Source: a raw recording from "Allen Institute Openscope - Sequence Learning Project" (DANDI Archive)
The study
Head-fixed mice passively watch three 2 s greyscale natural movie clips (A, B, C) while two-photon imaging covers four visual cortical areas at two depths each. Random-order sessions come before and after training on the fixed sequence A-B-C. The study asks whether cortical neurons come to predict a learned sequence, and whether this is common to several areas.

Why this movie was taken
It is one excerpt of many, not chosen for its content, from a random-order session after 4 training sessions, 24 min in. Awake female mouse 686385, 168 days old, Cux2-CreERT2;Camk2a-tTA;Ai93(TITL-GCaMP6f); posteromedial visual cortex (PM), 180 µm deep. GCaMP6f in upper-layer excitatory neurons brightens when a cell fires. Left: fluorescence, fixed contrast. Right: dF/F against each pixel's clip median, 0% (black) to +36% (white); flickering speckle is noise. One plane, 1.2 µm pixels; 161 frames, about 0.37 s apart, 4 raw frames averaged each, smoothed, motion-corrected by the authors. Onsets (s): C -1.2, B 0.8, A 2.8, B 4.8, C 6.8, B 8.8, grey 10.8, 12.8, B 14.8, 16.8, grey 18.8, C 20.8, A 22.8, grey 24.8, C 26.8, A 28.8, B 30.8, A 32.8, B 34.8, grey 36.8, 38.8, A 40.8, C 42.8, B 44.8, grey 46.8, 48.8, B 50.8, grey 52.8, C 54.8, B 56.8, C 58.8. Running speed is about 0 throughout.

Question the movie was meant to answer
Which cells in this field change brightness, when, and does this relate to the clips or grey screen?

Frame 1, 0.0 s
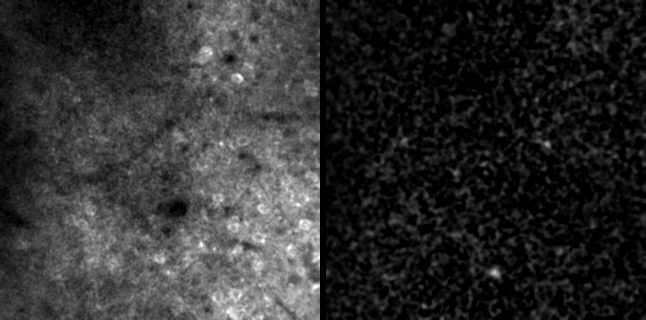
This is layer 2/3 of PM, a higher visual area, where excitatory neurons combine input from V1, thalamus and other cortical areas. When one spikes, calcium enters through voltage-gated channels and binds GCaMP6f, which brightens quickly and fades over several hundred milliseconds, so each flash is a slowed trace of recent firing. The resting fluorescence shows somata as rings, because the indicator fills the cytoplasm and is largely kept out of the nucleus, set in a haze of labelled dendrites and axons. Blood vessels carry no indicator and leave dark holes and streaks; the dim upper-left region probably lies beneath a surface vessel that absorbs light.

The random clip order mostly breaks up the trained A-B-C sequence, so the recording can ask which cells follow clip content, and whether any respond to grey or to a particular transition.

The mouse is stationary, about 1.2 s into clip C, and the population is mostly quiet. One roughly soma-sized spot in the lower part of the field stands clearly above its own median, probably a neuron that has just fired, and a smaller, weaker spot right of centre may be another cell or a process. Bright resting rings are not necessarily active: most show no dF/F rise. Only repeats of C can show whether this firing is tied to the clip.

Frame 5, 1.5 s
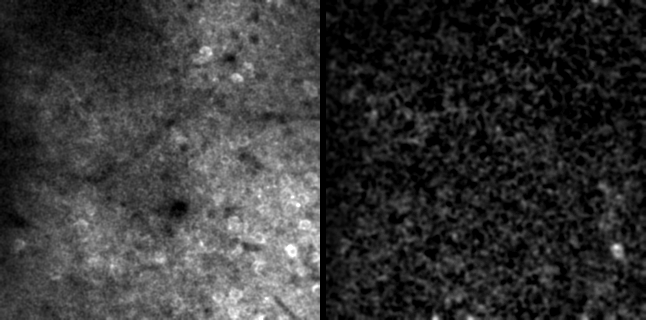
PM neurons fire sparsely and one after another through the switch from C to B at 0.8 s. The cell active at 0.0 s is back in the background by 0.4 s, when a soma near the central vessel rises weakly, 1.6 s into C. Before the switch, a cell at the lower-right edge and then one in the lower left flare, each for about one sample, which suits a short burst with fast calcium clearance.

At about 1.1 s, 0.3 s into B, several scattered somata are raised together. Most fade by 1.5 s, but one at lower right climbs further, its cytoplasm now a bright ring around the dark nucleus. That second rise suggests sustained or repeated firing, probably driven by B or by the change of clip; one presentation cannot separate these from spontaneous activity. The haze between somata climbs across the whole field after the switch, to about 3.5% above its median by 1.5 s. This is a real field-wide rise, probably shared activity in dendrites and axons.

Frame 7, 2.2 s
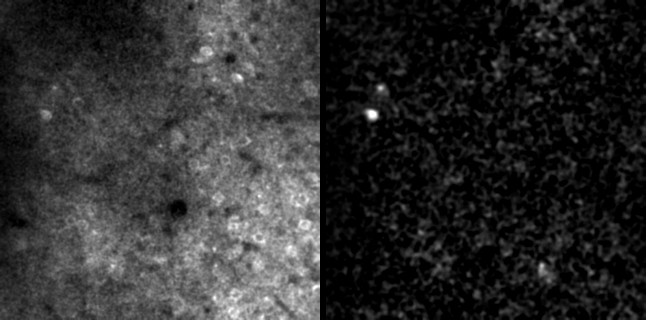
About a second into clip B, activity passes to a different small set of neurons. The lower-right cell that was bright at 1.5 s is nearly back to baseline by 1.9 s, so its firing had probably stopped and calcium was being pumped out. Meanwhile a cell beside the dim vessel-shadowed region, barely distinguishable before, jumps to near the top of the dF/F scale within one sample and stays there at 2.2 s. That persistence suggests a burst or continued spiking. A neighbour just above it rises more weakly, clearest at 2.2 s; it could share input with the first cell, but one coincidence cannot show that.

Two other cells in the lower right take brief turns, one at 1.9 s and another at 2.2 s. The staggered timing would fit cells tuned to different moments of B, but spontaneous firing remains possible until B repeats.

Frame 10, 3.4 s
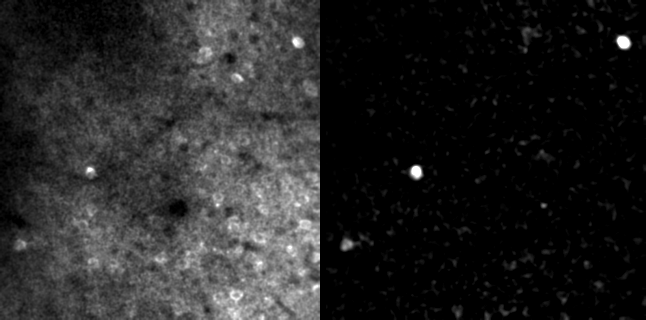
The switch from B to A brings in a new set of neurons. Late in B, at 2.6 s, the cell beside the vessel shadow has fallen almost to baseline, so its firing had probably stopped, while a few lower-right somata rise only weakly. The raised haze at 2.2 s also drops before the switch, so A did not cause that drop.

At 3.0 s, about 0.2 s into A, two widely separated neurons light up: one near the upper-right edge, already at the top of the dF/F scale, and one left of centre. Both are bright at 3.4 s, and the left one has strengthened, which suggests that it kept spiking. A third, weaker cell joins at lower left.

The timing fits visual drive by A's opening, but B-to-A also breaks the trained order, in which C follows B, so a response to an unexpected transition is possible, as is chance. A after C (22.8, 28.8 s), after B (32.8 s) and after grey (40.8 s) can help separate these.

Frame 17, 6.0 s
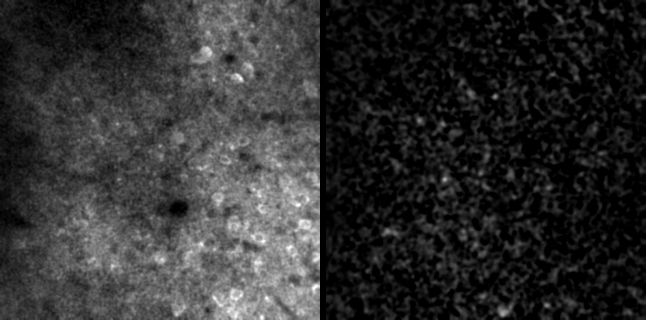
As clip A runs on, its opening responders fall silent and other cells take over, then B's return recruits only scattered single cells. The upper-right neuron drops from the top of the dF/F scale to about half of it between 3.4 and 3.7 s and is near baseline soon after, while the left one stays saturated until 3.7 s and fades over the next two samples, so it probably fired longer. One lower-right soma flashes at 3.7 s. Two cells, above centre and lower left, rise faintly at 4.1 s and more strongly at 4.5 s, before the switch, when a point-like lower-right signal, small enough to be a process, also appears 1.7 s into A.

At 5.2 s, 0.4 s into B, one neuron right of centre flares briefly, then a weak signal appears left of centre. The cell beside the vessel shadow, strongly active 1.1 s into the first B, shows no clear rise at the matching time, 6.0 s. This weakens the idea that B reliably drives it, although A-to-B is a trained transition and C-to-B was not, so context or trial-to-trial variability could explain the difference.

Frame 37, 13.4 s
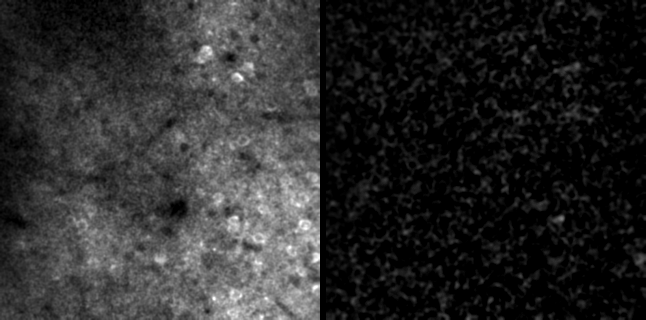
PM neurons keep firing sparsely as chance completes the trained A-B-C order with C at 6.8 s. At 6.3 s, 1.5 s into B, a loose lower-right cluster of somata rises together for one sample. At 7.1 s, 0.3 s into C, a small cell left of centre is raised and strengthens at 7.4 s, with weaker signals in the vessel-shadowed region and at right. From 7.8 s, 1.0 s into C, a soma near the central vessel brightens, and its neighbour joins it at 8.6 s, when both are very bright. The haze is low by then, so this is firing by individual cells, not a shared rise. Late C may drive them, because the first of the two was also weakly raised 1.6 s into the first C, at 0.4 s.

At 9.7 s, during B, the pair is silent and only spots at the upper and lower edges stand out.

Grey does not silence PM. A neuron beside the upper-right vessel jumps at 11.2 s, 0.4 s after B ends, dips at 11.5 s as a left-hand cell flares, and is at the top of the scale by 11.9-12.3 s. A small lower-right spot is then raised too, and a thin streak at the right edge may be an active dendrite. The early start fits a response to clip loss, but one example cannot exclude internally generated firing. By 13.4 s these signals have mostly faded.

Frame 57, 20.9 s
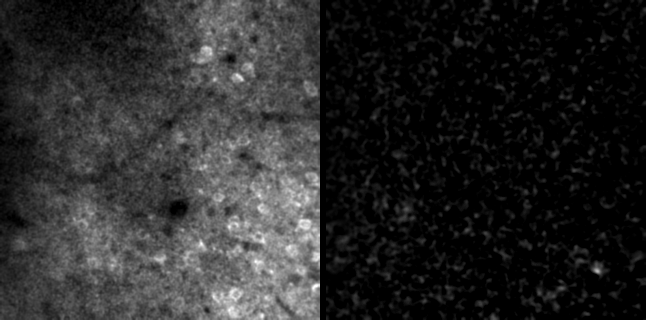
PM's quietest and busiest moments here depend only partly on the screen. Late in the second grey, two lower-right neurons fire in turn, one most strongly at 14.2 s and the other still raised at 14.5 s, again suggesting internally generated firing. At 15.6-16.0 s, about 1 s into B, an upper-edge neuron fires. It is the one seen at 9.7 s, also mid-B, and it rises again at 17.9 s, 1.1 s into the immediate repeat of B, so it is a good candidate for B tuning. The cell beside the vessel shadow is silent at its earlier B phase and rises only modestly at 16.4 s, so any link to B is weak or loosely timed.

At 17.1 s, 0.3 s into the repeat, several scattered somata are bright, including one near the central vessel. Two match cells raised at this phase of the first B but most do not, so B's opening drives the group unreliably. By 18.2 s, 1.4 s in, the lower-right cluster that rose at this phase of B at 6.3 s fires again. At 18.6 s a neuron on the shadow side of the upper-right vessel saturates.

In grey at 19.7 s these cells are silent, but a soma in the vessel-shadowed region fires strongly at 20.5 s with the screen still grey. The lower-right cell raised at 20.9 s, about 0.1 s into C, may have begun firing before C could drive it.

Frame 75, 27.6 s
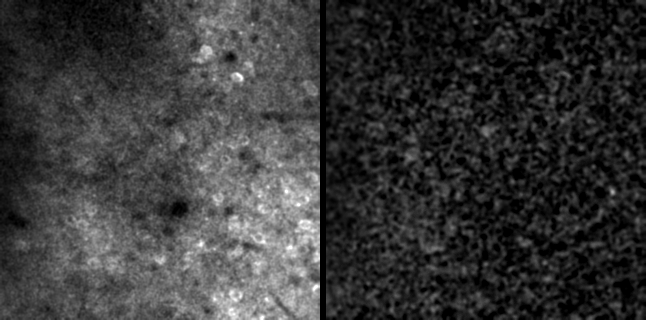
Clip A's opening again recruits the same two neurons, the strongest evidence so far for clip-locked firing. At 23.1 s, 0.3 s into A, cells near the upper-right edge and left of centre reach the top of the dF/F scale, as at 3.0-3.4 s. A followed B then and C now, which is its trained predecessor, so a response specific to the B-to-A transition becomes unlikely; A's early content probably drives them. Both are silent by 24.2 s, when a lower soma rises modestly. At 24.6 s, 1.8 s into A, several scattered cells fire, including the cell above centre that rose late in the first A.

Late C also repeats part of its earlier effect. At 22.0 s, 1.2 s into C, only a cell left of the central vessel stands out, and at 22.3 s it saturates. This is the first of the two cells that fired late in the previous C, while its partner rises only weakly. The lower cell active at 0.0 s does not return, weakening its link to C.

Half a second into grey, somata and haze fall almost dark, consistent with lost visual drive. By 26.4 s, still in grey, scattered lower cells rise modestly, probably from internal activity. At 27.6 s in C, the haze is about 5% above its median without strong somata, probably from shared activity in dendrites and axons.

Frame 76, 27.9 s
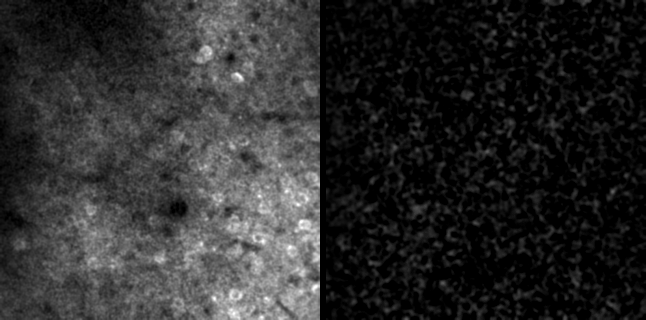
PM goes almost silent 1.1 s into C: no soma stands clearly above its median, and the faint spots left are close to noise. The lower cell active at this phase of the first C is absent again, and so is the cell left of the central vessel that had begun to rise by this phase of the two previous Cs. Mid-C therefore does not drive either on every presentation, although a weak response could be missed here.

The raised haze of 27.6 s falls from about 5% to about 1% above its median within one sample, without any neuron having fired strongly. The tissue stays in register to within about 0.4 µm and the resting rings keep their contrast, so movement is not evident. A fall in shared dendritic and axonal activity is more likely; in V1 the neuropil responds to visual stimuli more reliably than nearby somata [PMC5519560]. The previous C also raised the haze 0.4-0.8 s after its onset and let it fall later in the clip, so this may be a response to C's content. Because the fall happens while C is still playing, a haze drop in grey is not by itself evidence for lost visual drive.

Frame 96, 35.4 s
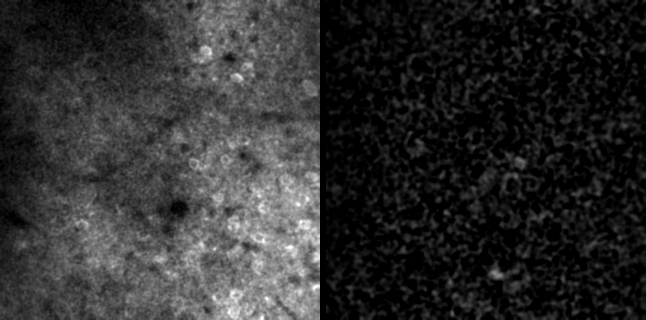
Clip A's opening drives the same two neurons for a third time. Late in C, at 28.3-28.7 s, one of the two late-C cells near the central vessel fires again without its partner. At 29.0 s, 0.2 s into A, the cells near the upper-right edge and left of centre saturate dF/F against a dark background, so this is firing by those cells, not a field-wide rise. At the next A, which follows B rather than C, the response is much weaker: at 33.1 s the upper-right cell reaches under two-thirds of the scale and the left one barely rises. Both had fired strongly after B at 3.0 s, so trial-to-trial variability explains this better than the transition does.

Later in A, a neuron right of centre saturates at 30.2 s, and the weak ring it shows at 30.5 s is its calcium clearing. A thin lower-right process, probably a dendrite, is raised 1.7 s into A at 30.5 s and 1.8 s into the next A at 34.6 s; the same spot rose late in A at 4.5 s, so late A may drive it. A bottom-edge cell also rises late in A at 34.3 s.

At 31.7-32.4 s, in B, a left-hand neuron fires strongly. It is not the vessel-shadow cell but the one that fired early in C at 7.1-7.4 s and in grey at 11.5 s, so it is not specific to B. At 35.4 s only weak signals remain.

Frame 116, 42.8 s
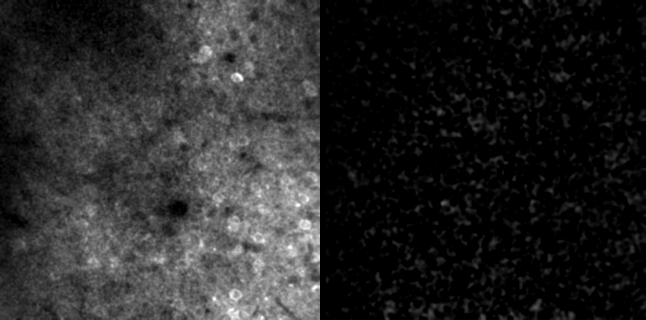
Grey brings out strong activity from a partly familiar set, after B again recruits its upper-edge neuron. That cell saturates at 35.7 s, 0.9 s into B and this time after A, the trained predecessor. B ends at 36.8 s, and by 37.2 s, 0.4 s later, the cell beside the upper-right vessel and a soma in the vessel-shadowed region are at the top of the dF/F scale. The vessel-side cell dips at 38.0 s, when a lower-right neuron and an elongated structure near the shadow fire, then saturates again from 38.4 to 39.1 s. At 39.1 s two lower somata are bright and a thin right-edge process, probably a dendrite, is raised. The same vessel-side cell began firing 0.4 s after B ended at 11.2 s, so a response to clip offset, to grey or to the missing C expected after B is plausible. It rose only weakly in the grey after B at 18.8 s, so any such response is unreliable. By 40.2 s only that cell remains weakly raised.

A's opening works after grey too. The upper-right responder reaches about half scale at 41.0-41.3 s, and the left one saturates at 41.3-41.7 s, so the pair has now fired after B, C and grey. At 42.5 s, 1.7 s into A, the thin lower-right process is raised, as late in earlier As. The quiet at 42.8 s, right at C's onset, says nothing about C.

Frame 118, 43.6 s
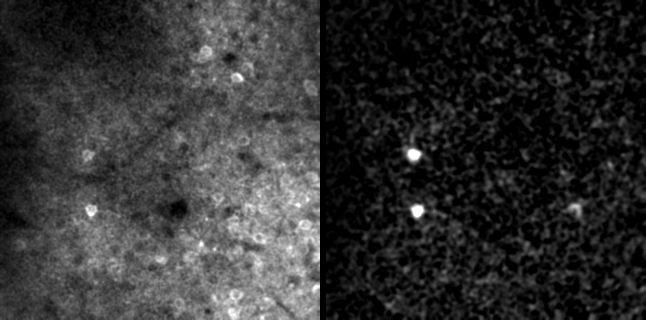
Two left-hand neurons begin firing strongly well into clip C, not at its onset. Both are near baseline 0.4 s into C, yet by 43.6 s, 0.8 s in, both are near the top of dF/F and their cytoplasm forms clear rings. That rise within one sample suggests near-simultaneous bursts. A weaker, hook-shaped signal at right is probably a third cell.

The delay suggests that a feature within C, rather than the clip change, recruits the pair, perhaps through shared input. At this same phase of C at 27.6 s the upper cell was only weakly raised, and the lower one fired later in that clip, at 28.3 s, so C does not reliably recruit them together. C followed grey then and A now, where training predicts B, so surprise or context is possible, but so is spontaneous co-firing.

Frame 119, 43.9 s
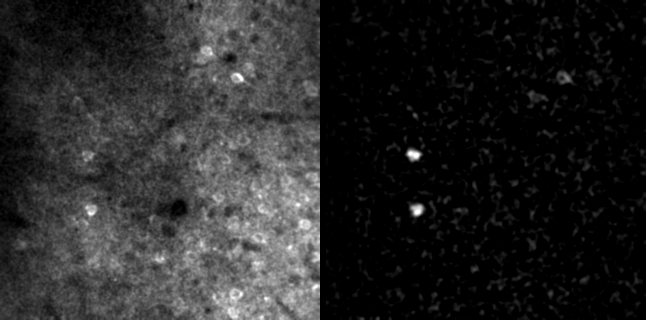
The two left-hand neurons keep a high calcium load as clip C continues, 1.1 s in, but have probably passed their peak. Both somata remain far above baseline, though their signals are less uniformly saturated than at 43.6 s. This would fit a burst that has ended or slowed while calcium is being cleared; clipping at the top of the scale may hide how far each has fallen. The weak signal at right has vanished, so it was brief at most. A faint ring now appears at a soma beside the upper-right vessel, probably weak firing.

The surrounding haze drops from about 2% above its median to about 1% below it while the pair stays bright, so their firing is not part of a field-wide rise. A similar drop came at this same phase of C at 27.9 s, which makes a C-locked change in dendritic and axonal activity more plausible. Stray screen light is an unlikely source, because it should brighten the dark vessel lumen as much as the tissue around it, and the lumen barely follows the haze.

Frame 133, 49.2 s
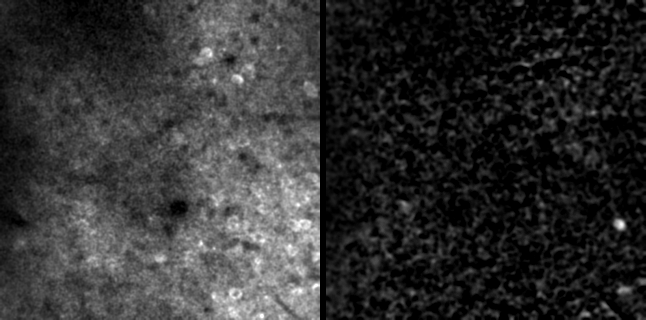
The left-hand pair's burst ends within C: both cells are much reduced by 44.7 s, just before B, the lower one having stayed bright a sample longer, as a left-edge neuron and a few weaker spots at right rise. At 45.1 s, 0.3 s into B, a soma below the central vessel fires. It also rose at the opening of B at 8.9 and 17.1 s, so B's early content may drive it.

One second into B, an upper-edge neuron saturates dF/F, almost alone against a dark field, and is silent again by 46.5 s. The same cell fired 0.8-1.3 s into four earlier Bs (9.7, 15.6-16.0, 17.9 and 35.7 s), so it is now the best candidate for B tuning, although it missed three other Bs and is therefore unreliable.

Grey leaves PM nearly silent at 47.3 and 48.4 s, apart from a modest single-cell rise at 48.0 s. The cell beside the upper-right vessel stays dark at the phase when it fired in two earlier greys after B, weakening a fixed offset response.

At 49.2 s the screen has simply stayed grey. A lower-right soma-sized spot and diffuse haze rise together; the tissue has not shifted, so this is probably internally generated activity, with the haze coming from dendrites and axons.

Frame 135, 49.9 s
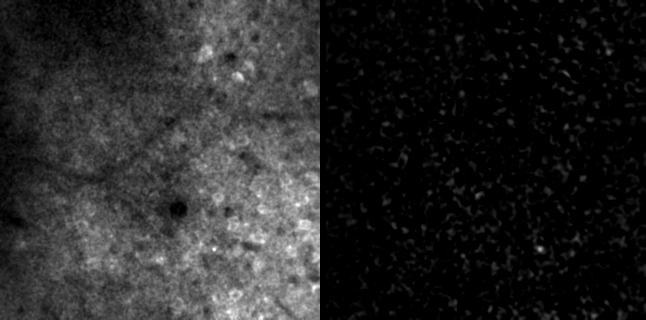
PM settles into near silence about 1.1 s into the second consecutive grey, after a few brief single-cell events. The lower-right spot falls from well above its median to near background by 49.5 s, which suits a short burst and fast GCaMP6f decay. At 49.5 s a soma in the vessel-shadowed region flares for one sample; it is the one that fired in grey at 20.5 and 37.2 s. A weaker signal near the lower-right edge persists from 49.2 s. Both are gone by 49.9 s, leaving one tiny raised point below centre, more likely a process than a soma.

The haze collapses while the screen stays grey, so a clip change is not needed to explain it. The tissue stays in register and the resting rings keep their contrast across the drop, so movement is not evident either. The haze therefore probably carries internally generated shared activity as well as any clip-driven part, and the brief somatic firing was probably internally generated too.

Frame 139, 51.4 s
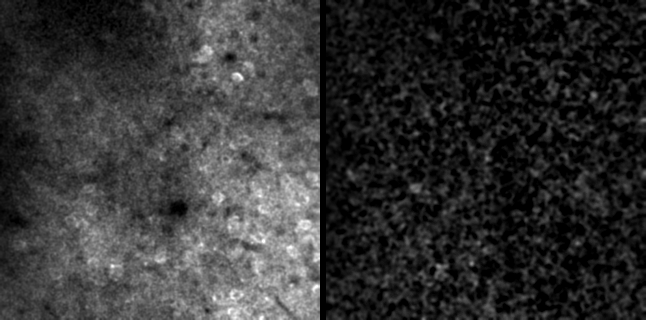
PM leaves grey with two neurons to the right of the central vessel firing in succession, but B does not bring in a broad group. The field is still almost silent at 50.3 s. At 50.6 s one soma rises, about 0.2 s before B, so B probably did not trigger it; spontaneous firing is likely.

At 51.0 s, 0.2 s into B, that cell is fading while its lower neighbour jumps to about 70% of the dF/F scale and shows a bright cytoplasmic ring, consistent with a burst. This neighbour also fired 0.3 s into B at 17.1 s, so B's onset could drive it, but it was quiet at most other B onsets. The rest of the scattered group seen at 17.1 s does not reappear, so B's opening does not reliably recruit it.

By 51.4 s both have faded, with weak spots at left, and the haze has jumped across the field to about 3.5% above its median. The tissue stays in register, so the rise probably reflects shared activity in dendrites and axons as B begins rather than movement.

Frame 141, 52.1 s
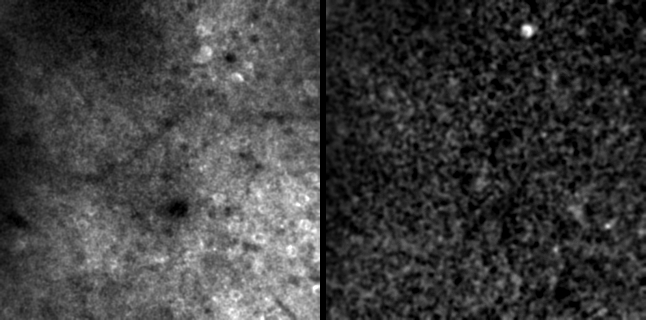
Clip B recruits a single neuron near the upper edge, but not the one that has marked mid-B before. This cell is at baseline at 51.4 and 51.8 s, then saturates dF/F by 52.1 s, 1.3 s into B, suggesting a burst too late to be a simple onset response. It lies about 30 µm deeper into the field than the upper-edge cell that fired about 1 s into five earlier Bs, and that cell stays silent in this one. The new cell had shown only a weak rise in B at 5.2 s, so one strong event cannot show that B drives it. The usual cell's failure after grey does not show an effect of context, because it fired in B after grey at 15.6 s.

A small lower-right spot and a diffuse patch beside it rise weakly. The haze is now about 6% above its median, its highest in the movie so far, with the tissue still in register. Earlier Bs also tended to raise the haze about a second in, so this is probably a strong instance of clip-driven activity in dendrites and axons, perhaps added to internal fluctuation.

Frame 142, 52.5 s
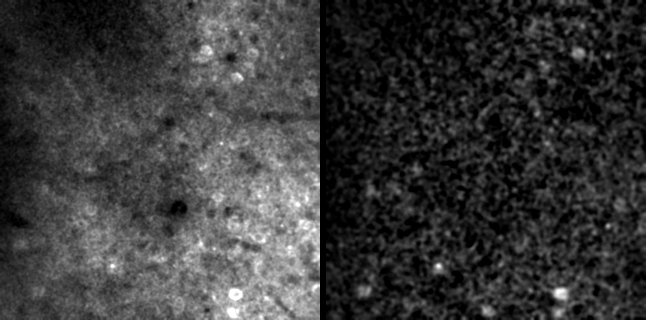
Late in B, 1.7 s in, activity passes from the neuron near the upper edge to a small lower group. The upper cell drops from saturation to near background within one sample, which fits a brief burst in B's later half.

Two adjacent somata near the bottom edge brighten together, the upper one near the top of the dF/F scale, probably from a burst. A compact spot at lower left also rises, small enough to be a process or the edge of a soma, with two weaker spots nearby. The haze is still high, about 4% above its median, which lifts every signal slightly but cannot account for these local rises. Late-B content could drive the group, but chance co-firing remains possible.

A cell near the upper-right vessel rises moderately, 0.3 s before grey begins. It lies about 19 µm from the vessel-side cell that fired in two earlier greys, which stays dark, so it says nothing about that cell's response to clip offset.

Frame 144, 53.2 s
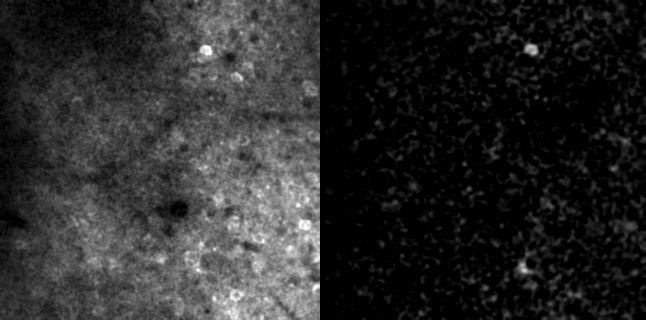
PM passes from clip B into grey with its late-B group falling silent and a different neuron firing beside the upper-right vessel. The adjacent pair near the bottom edge is much reduced by 52.9 s, 0.1 s into grey, so this drop probably began before grey could act. By 53.2 s, 0.4 s into grey, a cell on the vessel's near side, toward the shadowed region, stands far above its median with a filled, bright soma, suggesting a burst.

This is not the vessel-side cell that fired 0.4 s into two earlier greys, which stays dark here. It is the one that saturated at 18.6 s, at the very end of another B, so late B, clip offset or spontaneous firing could each explain it. The usual grey candidate has now failed in this grey after B as well, so any offset response it has is unreliable.

A lower crescent-shaped signal may be part of a soma or a process. The haze falls back to its median with the tissue in register, which would fit a loss of clip-driven dendritic and axonal activity.

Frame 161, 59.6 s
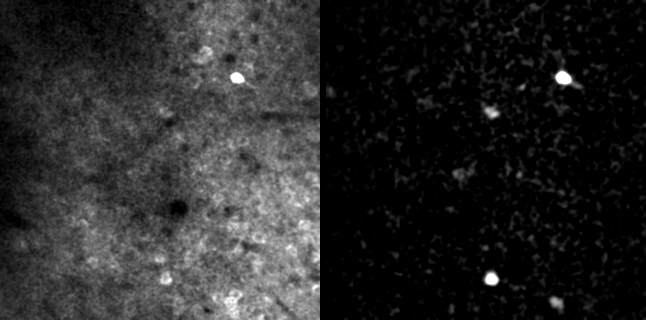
Activity passes through several small neuron sets, and both late C and mid-B recruit cells they recruited before. In grey, lower cells fire at 53.6 and 54.0 s before PM falls almost dark by 54.4 s. At 55.5 s, 0.7 s into C, a bottom-edge soma and one above the central vessel fire. From 56.2 to 56.6 s, late in C, two neighbouring somata near the central vessel are very bright. They are the pair of 8.6 s, and at least one of them also fired late in C at 22.3 and 28.3 s, so late-C content is a likely drive.

The strong left-hand pair of 43.6 s does not reappear in either C, arguing against reliable drive by C.

B is quiet at 57.3 s, but at 57.7-58.1 s, about 1 s in, the upper-edge mid-B neuron saturates again, its sixth B of ten. The cell that fired alone near the upper edge at 52.1 s follows at 58.1-58.5 s, again after the first second of B, so B may recruit the two in order. A bright cell on the far side of the upper-right vessel fires with them, is lower at C's onset, then saturates 0.8 s into C, lighting a short adjoining process, probably its dendrite, which suggests renewed spiking. Around that onset the left A responder and one late-C cell also fire, so neither is perfectly selective, and a lower cell saturates from 59.2 s.

